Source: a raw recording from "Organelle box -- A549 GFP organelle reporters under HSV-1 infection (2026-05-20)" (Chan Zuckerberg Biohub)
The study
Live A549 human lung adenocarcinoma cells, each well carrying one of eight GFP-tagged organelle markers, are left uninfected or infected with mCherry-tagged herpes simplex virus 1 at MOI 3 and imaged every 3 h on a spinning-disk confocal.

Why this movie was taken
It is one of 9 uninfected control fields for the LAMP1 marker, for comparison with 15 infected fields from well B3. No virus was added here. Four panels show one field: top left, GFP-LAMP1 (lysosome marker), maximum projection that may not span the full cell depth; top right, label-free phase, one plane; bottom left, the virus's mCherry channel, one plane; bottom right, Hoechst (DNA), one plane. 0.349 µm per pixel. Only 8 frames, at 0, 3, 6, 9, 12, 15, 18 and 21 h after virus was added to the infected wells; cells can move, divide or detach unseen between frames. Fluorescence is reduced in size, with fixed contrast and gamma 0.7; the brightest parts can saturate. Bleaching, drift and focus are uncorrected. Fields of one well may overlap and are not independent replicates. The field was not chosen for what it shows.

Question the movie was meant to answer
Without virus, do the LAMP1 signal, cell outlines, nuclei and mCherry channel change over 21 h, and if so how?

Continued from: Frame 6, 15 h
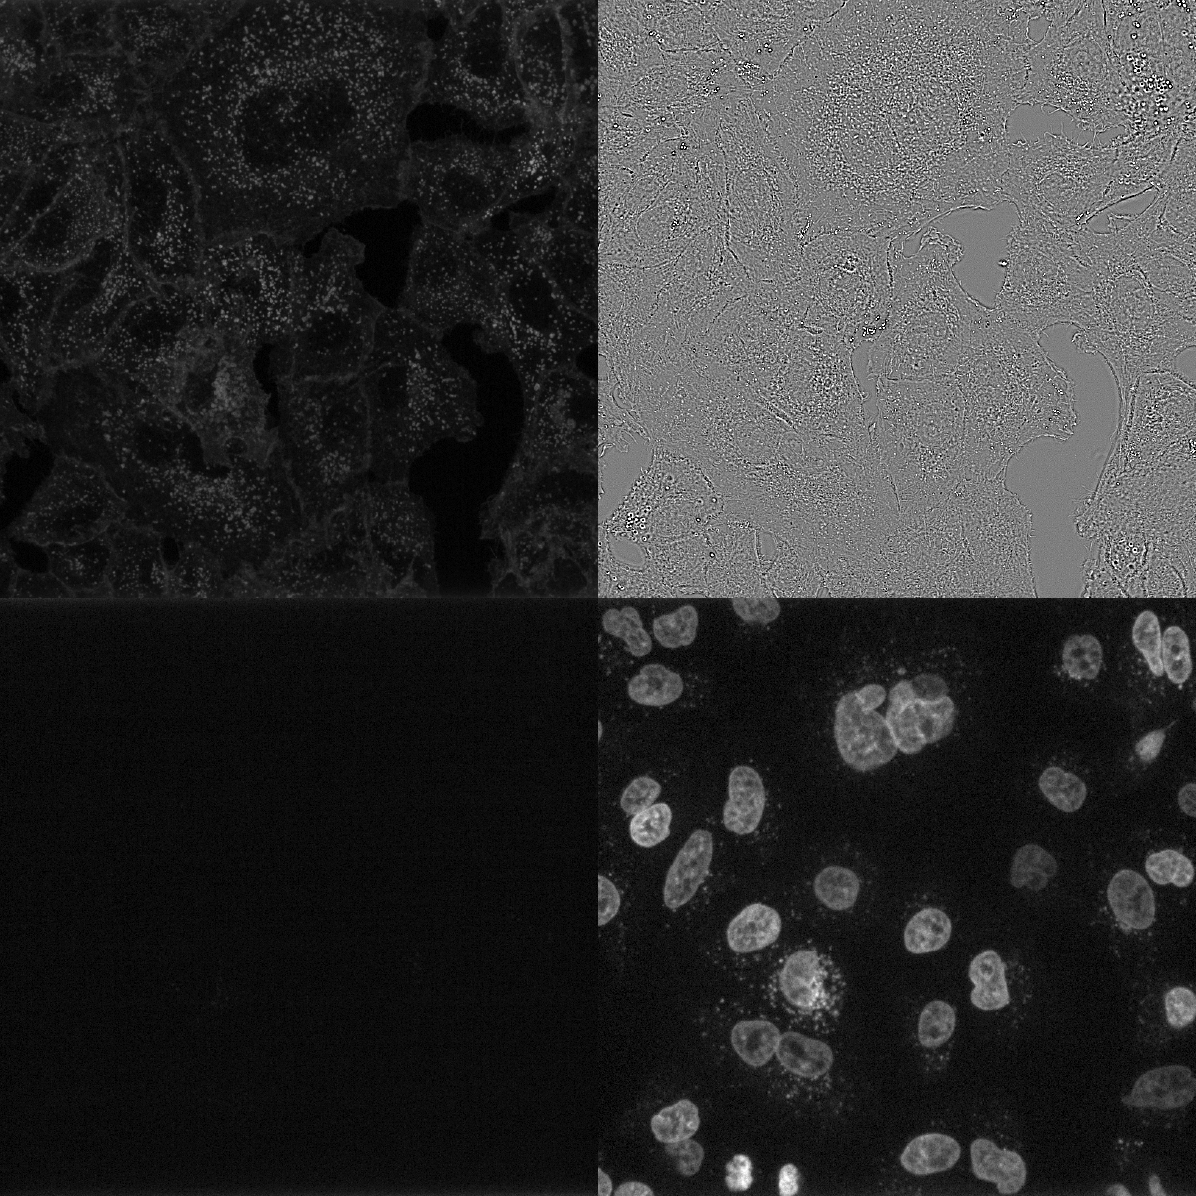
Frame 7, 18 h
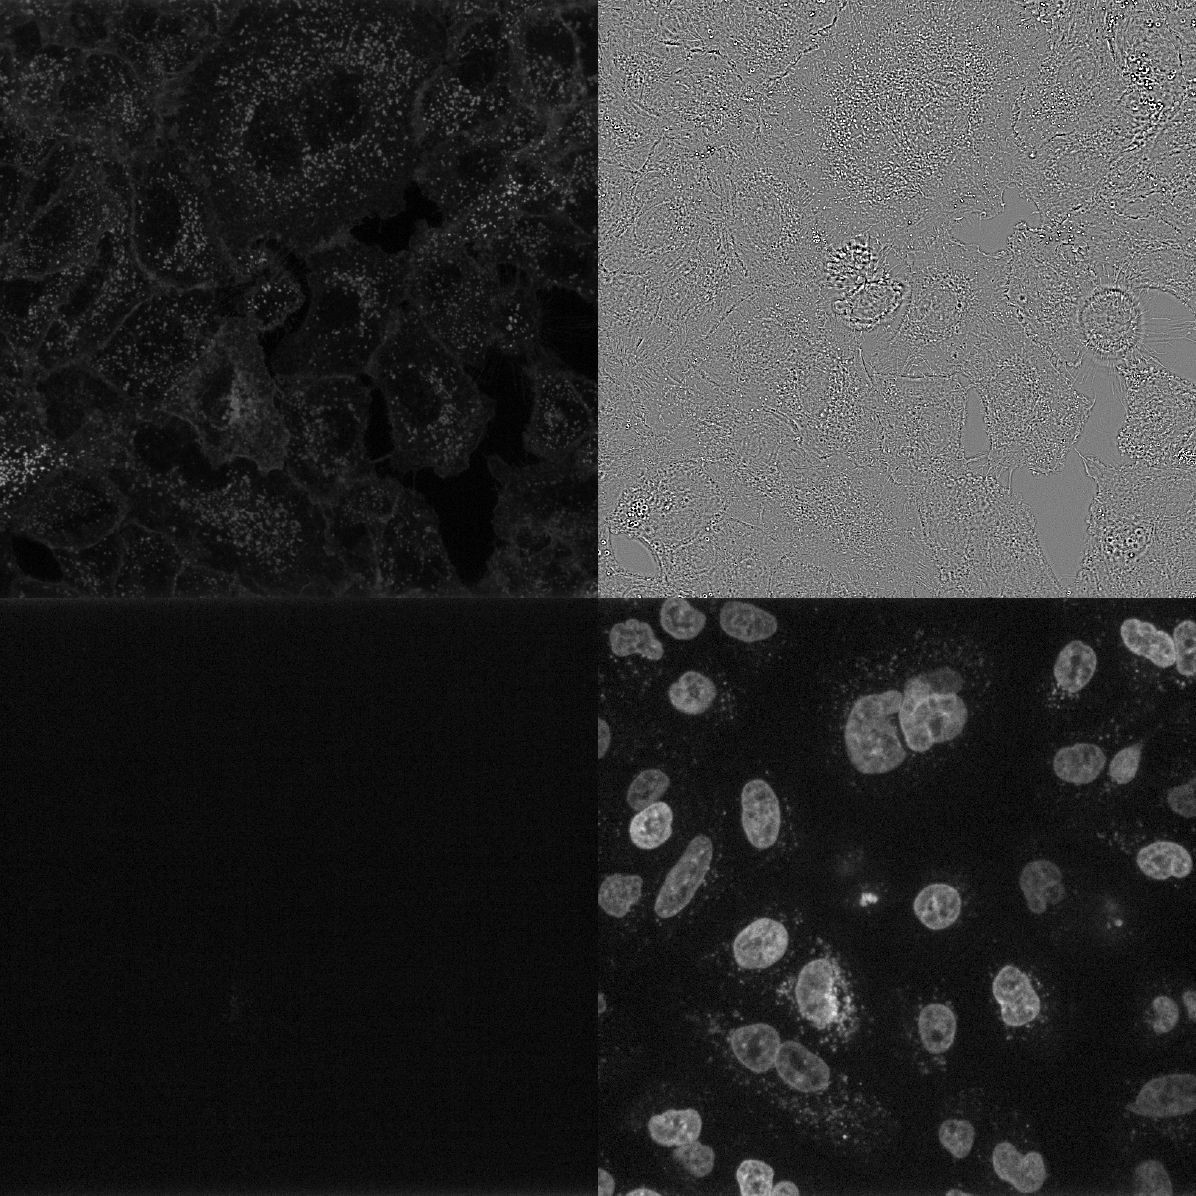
Two cells are caught at different stages of division. Beside the cell with the kidney-shaped nucleus, at the lower-right tip of the original upper-left island, a cell that was flat at 15 h has rounded and pinched into two lumpy bodies. Retraction fibres span the substrate it bared. Its round nucleus has given way to one small, dense chromatin mass in one body and a dim blur, probably out of plane, in the other. This fits late anaphase or telophase, when the cortex often blebs as the furrow tightens. Apoptotic cells also shrink and condense chromatin, so one frame cannot exclude death, but two similar bodies favour cytokinesis.

Below the upper daughter of the former lone cell, a right-hand cell has rounded into a smooth sphere about 22 µm across, still anchored by retraction fibres. Its chromosomes are probably above the Hoechst plane, where only faint spots remain, so its mitotic stage is unknown. Two small nuclei near the right edge suggest a completed division. Another is likely low in the central island, where a small round nucleus with less than half the Hoechst signal replaces a large oval one, near a compact, thick cell that may be its sister.

The central-island cells have nearly filled the upper bare area, while a slit has opened behind the rightward-spreading neighbour. The bridge cell's pointed nucleus is intact and slightly larger, weakening the early-death reading. A LAMP1-bright process, probably from an incoming cell, covers the bare substrate at the left edge. mCherry shows only faint specks over the lysosome-rich cell, again fitting autofluorescence.

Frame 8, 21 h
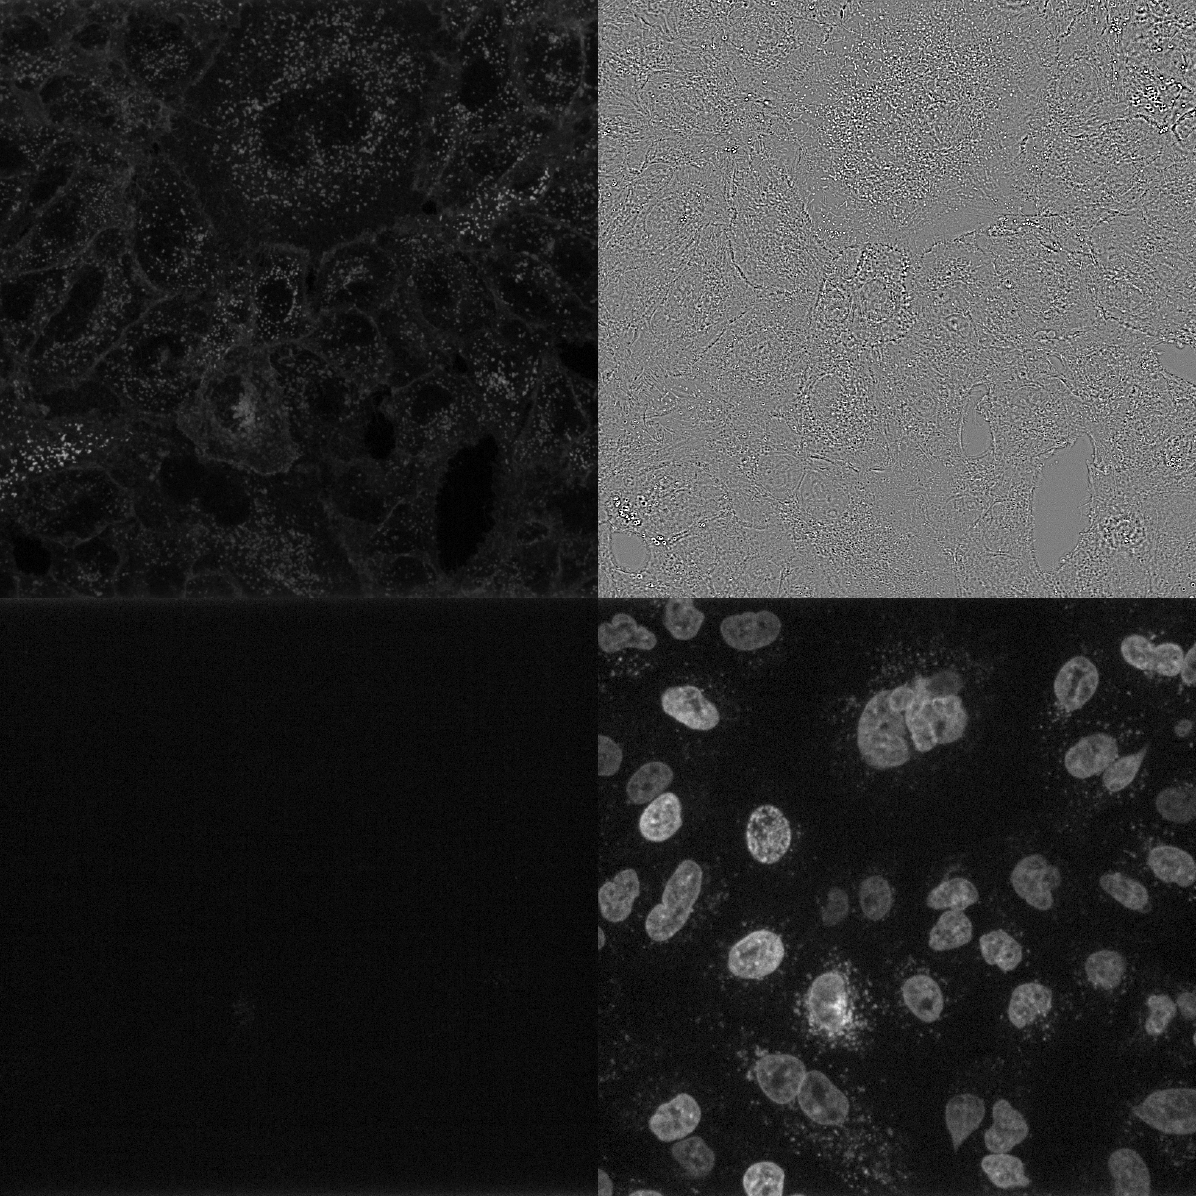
Several divisions have now been completed. Where the cell was pinching in two at 18 h, two small, smooth nuclei now lie, dim because they are probably partly above the Hoechst plane. Intact paired nuclei support cytokinesis over death. Part of this pair is still thick and granular, fitting incomplete respreading, and LAMP1 puncta surround its nuclei.

The rounded right-hand cell has been replaced by flat cells with two nuclei of nearly equal size, probably its daughters. A touching pair has replaced the round nucleus in the central island. The indented nucleus below and to its right has probably divided too: two nuclei lie there, each with about half its Hoechst signal, as expected when replicated DNA is shared. In the upper-left island, one oval nucleus has turned coarse-grained, suggesting prophase. Traced back through the frames, it is probably a daughter of the coarse-grained nucleus at 0 h, giving a cycle of roughly 18–21 h.

Spreading daughters and lamellae have closed the bare areas beneath the giant cell and where the sphere stood, leaving a few smooth-edged holes in about 2–4% of the field. The LAMP1-bright process at the left edge has pushed farther between its neighbours.

Over 21 h, then, virus-free cells divided, moved and crowded together. LAMP1 stayed punctate in most cells but gathered beside the kidney-shaped nucleus in one, and mCherry stayed nearly empty. The giant cell stayed multilobed, and Hoechst specks persisted.

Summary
Virus-free A549 cells grew and moved from separate islands into an almost continuous sheet. Roughly 30 nuclei at 0 h became about 45 at 21 h, through division plus some movement across the field edge. The clearest early division ran from facing DNA masses at 0 h to interphase-like daughters at 3 h. Others probably followed by 6, 9, 12, 15 and 18 h. Several more were completed between 18 and 21 h, including one cell caught pinching in two and one that had rounded up. No death is established.

Migration and spreading closed the substrate, from about a third of the field bare at 0 h to 2–4% at 21 h: the binucleate cell met the central island by 6 h, right-hand cells bridged a gap by 12 h, and lamellae left only a few holes by 21 h. Lysosomes moved with their cells, appeared in both daughters, and sometimes gathered on the advancing side. Motor transport and centrosome position probably explain this, but neither was visible.

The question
Largely answered for this field. LAMP1 stayed punctate with a weak border signal in most cells but dimmed: its mean over cells fell by about 40% and its brightest puncta by half. Signal summed over the field fell only 13%, as cells came to cover more of it. Three other uninfected fields of the well also lost a third or more of puncta brightness, while their field totals rose 8–18%. Thinning and sharing over a growing sheet therefore probably explain much of the dimming, although bleaching offset by new synthesis, or focus, cannot be excluded. The giant cell dimmed without dividing, so dilution by division is not the whole cause. One cell, with the kidney-shaped nucleus, changed layout: its puncta blurred by 9 h and gathered beside the nucleus from 12 h.

Cell outlines clearly changed, as islands merged, cells rounded and respread, and gaps closed. Nuclei multiplied, smoothed after division and sometimes became pointed, without a shared change in chromatin pattern. mCherry stayed nearly empty. Faint specks on LAMP1 puncta of several cells at 0 h had mostly faded by 3 h, with traces later; other uninfected fields behaved alike, fitting bleaching autofluorescence. In two infected fields, by contrast, mCherry filled cells, bare substrate opened and total LAMP1 signal fell by about 60%. Virus is therefore unnecessary for crowding, rounding, multinucleation or gradual LAMP1 dimming. One well and 3 h gaps cannot give well-to-well variation or precise rates.

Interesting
1. The cell with the kidney-shaped nucleus keeps dense LAMP1 signal, Hoechst specks and faint mCherry-channel specks while neighbours divide, and its LAMP1 collapses to one side of the nucleus. It may store lipofuscin, an autofluorescent lysosomal residue [PMC7699382], or be senescent. The overlap is fairly clear, the cause a guess. Unstained spectral imaging, LysoTracker and senescence-associated β-galactosidase would test it.

2. The giant and binucleate cells show no division in 21 h, yet a probable daughter of the coarse-grained nucleus at 0 h looks prophase-like at 21 h. Polyploid cells may be arrested while a normal daughter completes a cycle in about 18–21 h. I have moderate confidence in non-division and in the lineage, since that nucleus moves little between frames. FUCCI imaging every 10 min, with p53 and p21 staining, would test it.

3. LAMP1 clusters lay ahead of nuclei in advancing cells (6, 12, 15 h), and one loosened after its cell moved. Lysosome position may mark or aid polarity. Confidence is low, from three cells. A centrosome marker, tracking, and dynein or BORC–Arl8 perturbation would test it.

